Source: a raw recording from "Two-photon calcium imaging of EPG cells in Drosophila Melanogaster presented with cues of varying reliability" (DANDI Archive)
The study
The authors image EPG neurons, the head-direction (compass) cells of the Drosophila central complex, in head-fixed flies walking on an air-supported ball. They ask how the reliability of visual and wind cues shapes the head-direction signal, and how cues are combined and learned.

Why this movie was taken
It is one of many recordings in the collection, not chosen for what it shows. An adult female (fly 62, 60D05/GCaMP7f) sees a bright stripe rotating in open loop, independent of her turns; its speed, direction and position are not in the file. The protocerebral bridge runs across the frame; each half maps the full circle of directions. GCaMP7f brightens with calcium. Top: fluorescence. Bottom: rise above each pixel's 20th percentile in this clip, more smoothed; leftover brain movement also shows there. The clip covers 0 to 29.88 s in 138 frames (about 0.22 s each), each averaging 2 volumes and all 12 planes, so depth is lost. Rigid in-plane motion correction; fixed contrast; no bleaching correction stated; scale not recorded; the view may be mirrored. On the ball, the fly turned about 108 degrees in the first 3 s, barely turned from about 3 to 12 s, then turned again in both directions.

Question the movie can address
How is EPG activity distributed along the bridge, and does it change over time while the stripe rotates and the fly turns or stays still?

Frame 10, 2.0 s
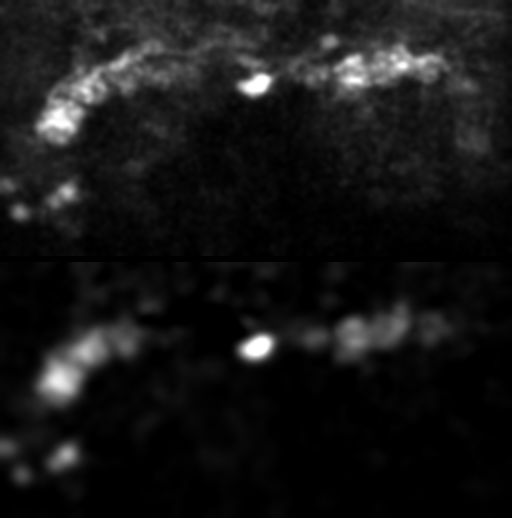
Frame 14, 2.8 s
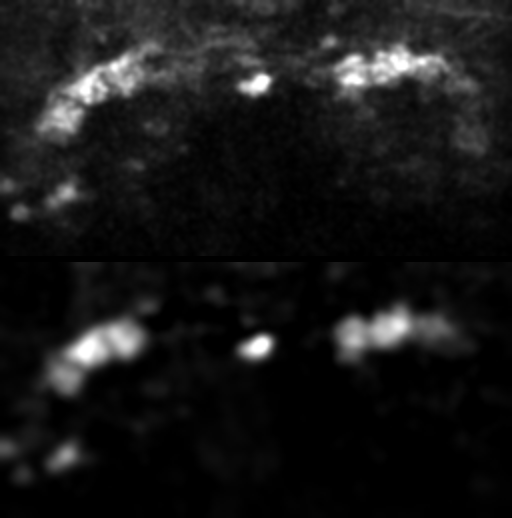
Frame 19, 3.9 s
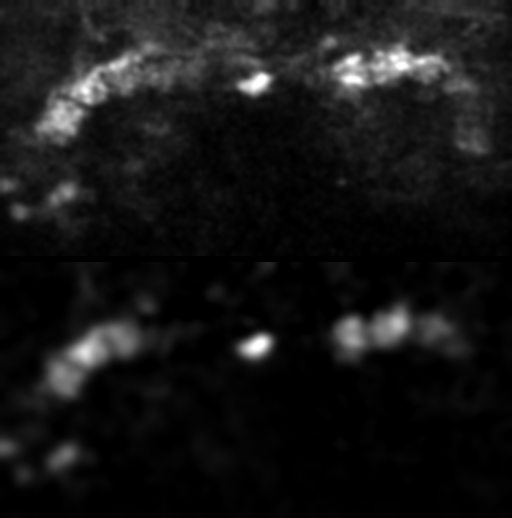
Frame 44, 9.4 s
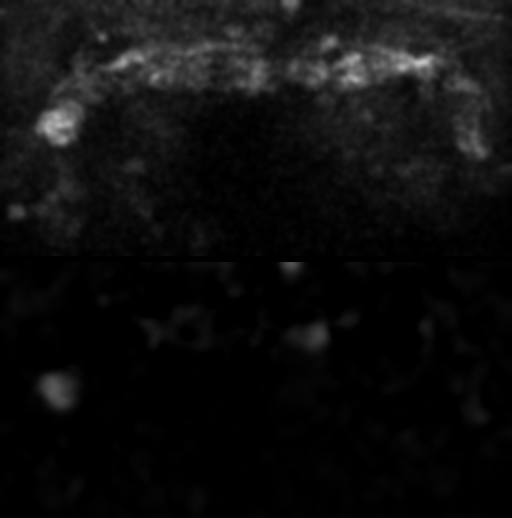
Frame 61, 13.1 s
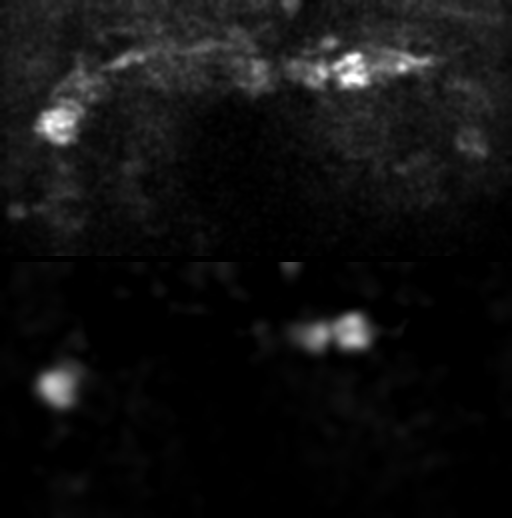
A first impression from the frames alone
The compass moves as a sawtooth: slow steps always in one direction, then a fast reset, rather than going out and back. Seen: in most cycles activity leaves the outermost glomerulus for its inner neighbour and sometimes further medially (1.5 to 2.8 s, 9.4 to 10.9 s, 13.1 to 14.4 s, 17.0 to 19.6 s, 24.9 to 27.3 s, 28.1 to 29.0 s), while the opposite half steps laterally, which is the same map direction. Apart from a partial slip near 3.3 to 4.1 s and a weak return near 11.3 to 12.4 s, I see no clear stepwise retreat. At 19.6 and 27.3 s the bump is at its most advanced and broad, and within about 0.8 s the outermost glomerulus leads again. Inference: the stripe drags the bump one way for part of each lap, then the bump is recaptured, either by jumping back or by skipping forward over the remaining headings. The earlier description of leaving and returning hides this direction. Candidate causes are a stripe too fast for the ring to follow, a visual map covering only some headings, or a gap in the display where the stripe disappears.

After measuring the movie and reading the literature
Compass returns each lap, not a sawtooth
While a bright stripe circled one fly, its compass activity came back to the same place about every 3.8 seconds, eight times in 30 seconds, but it crept clearly one way in only three of those eight cycles and partly the other way in two, so a steady one-way sawtooth is not supported.

The decisive tests, aligning the compass to stripe position and reversing the stripe, cannot be run: neither is in the file. The test that could be run, whether the bump moves with one sign, came out against a strict sawtooth.

What is seen is a regular return. Activity gathers at the innermost right glomerulus eight times of eight, 3.7 to 3.9 s apart, with its outermost left partner found at seven of them. This continues while the ball is nearly still, so turning does not make the rhythm. That the stripe makes it is inferred. The Methods list 90 and 180 degrees per second, near the 3.85 s cycles of this clip and fly 68 and the 1.9 s cycles of fly 30 and, weakly, fly 66. A second clip of this fly has no such rhythm, and the 30 s recording does not match the 60-s blocks described.

In three of eight cycles the bump creeps forward, by 26 to 196 degrees, under every normalisation and glomerulus set tried. Two cycles contain slow backward movement in all settings, one depends on the method, one is too weak to read and one was not scored. Net circulation falls from +0.50 to -0.23 between 12-20 and 20-30 s. Of four returns scored, three took 0.3 to 0.6 s and one weak one 3.9 s.

The data preparation matters here. Each frame averages two volumes (0.22 s), so a fast return spans only two or three frames, and slow calcium decay can leave an old bump lit beside a new one: a jump cannot be told from a rapid sweep. Averaging 12 planes may mix a cell body with the innermost left glomerulus; most phase estimates leave that region out. Neither would create the rhythm or the early forward creep. A 30 s excerpt holds too few cycles to say how common each pattern is.

Other flies do not repeat the sawtooth (0 of 4 movies). Fly 68 rocks out and back, with slower arrivals than departures, the opposite asymmetry. Fly 30 rotates one way almost without pause.

Partial following with recapture by an uneven visual pull would fit, but this is untested, as are a dimmer display sector and the influence of turning. A bridge model already has bumps sliding for slow and jumping for fast stimuli, and the source paper's open-loop figure was not available. What may be new is small: a change of direction from cycle to cycle within one clip of one fly.

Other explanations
1. Ring generally too slow for the stripe: 10%; fly 30 rotates almost continuously at about twice the lap rate, but that is one fly. 2. Display gap: 5-10%; Methods describe 360 deg coverage with one upper panel missing on the fly's right; a dimmer sector is possible. 3. Uneven or partial visual map: 40%, untested; compatible with the best explanation and with fly 68's rocking. 4. Own turning: unlikely source of the rhythm (peaks at 5.23 and 9.16 s with the ball nearly still), 15-20% for the direction changes, since turning is large after 17 s. 5. Calcium decay and cross-fade making two positions look like one sliding or jumping bump: 60% as a contributor, especially after 20 s. 6. Motion or baseline subtraction as source of the early forward phases: <5%; four normalisations of the fluorescence panel agree. 7. An internal rhythm unrelated to the stripe: 10%; not excluded without a stripe log.

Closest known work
Nearest opened: PMC5306390 (passages), a spiking bridge model whose bump slides for slow and jumps for fast stimuli and follows a rotating bar. Same: creep versus jump. Different: simulation; no repeated laps or alternating direction. PMC12321575 (opened, passages): same data and protocol; its open-loop figure not seen. PMC5440168 (opened, passages): two EPG bumps, one per half of the bridge; notes that cue jumps can reset the bump; mainly darkness. PMC12724720 (opened, passages): visual plasticity anchoring the bump; closed loop. PMC11349202 (opened; search terms gave no match): model. PMC10354184 (abstract only): monarch compass cells under revolving and varying cues. Left as new: at most a description of cycle-to-cycle changes in one clip and the contrast with fly 68, if Extended Data Fig. 7 does not show it.

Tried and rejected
PCA phase for the main movie: loading angles bunch in the medial half, making late cycles look like forward laps; its 36 forward/12 backward count, which favours the reader, was set aside for that reason. Glomerulus phase with and without L1/L2, right half only, four normalisations: early forward phases robust, 25-27 s not, and over 20.5-23.2 s one of 12 settings gave +235 deg against -90 to -120 in the rest. Skewness of the L8/R1 index (+0.43 main, -0.29 fly 68): few cycles, no surrogates. Bright spot near L1 not identified as soma or neuropil. Literature searches found no direct match; Seelig and Jayaraman 2015 and Kim et al. 2017 were not read.

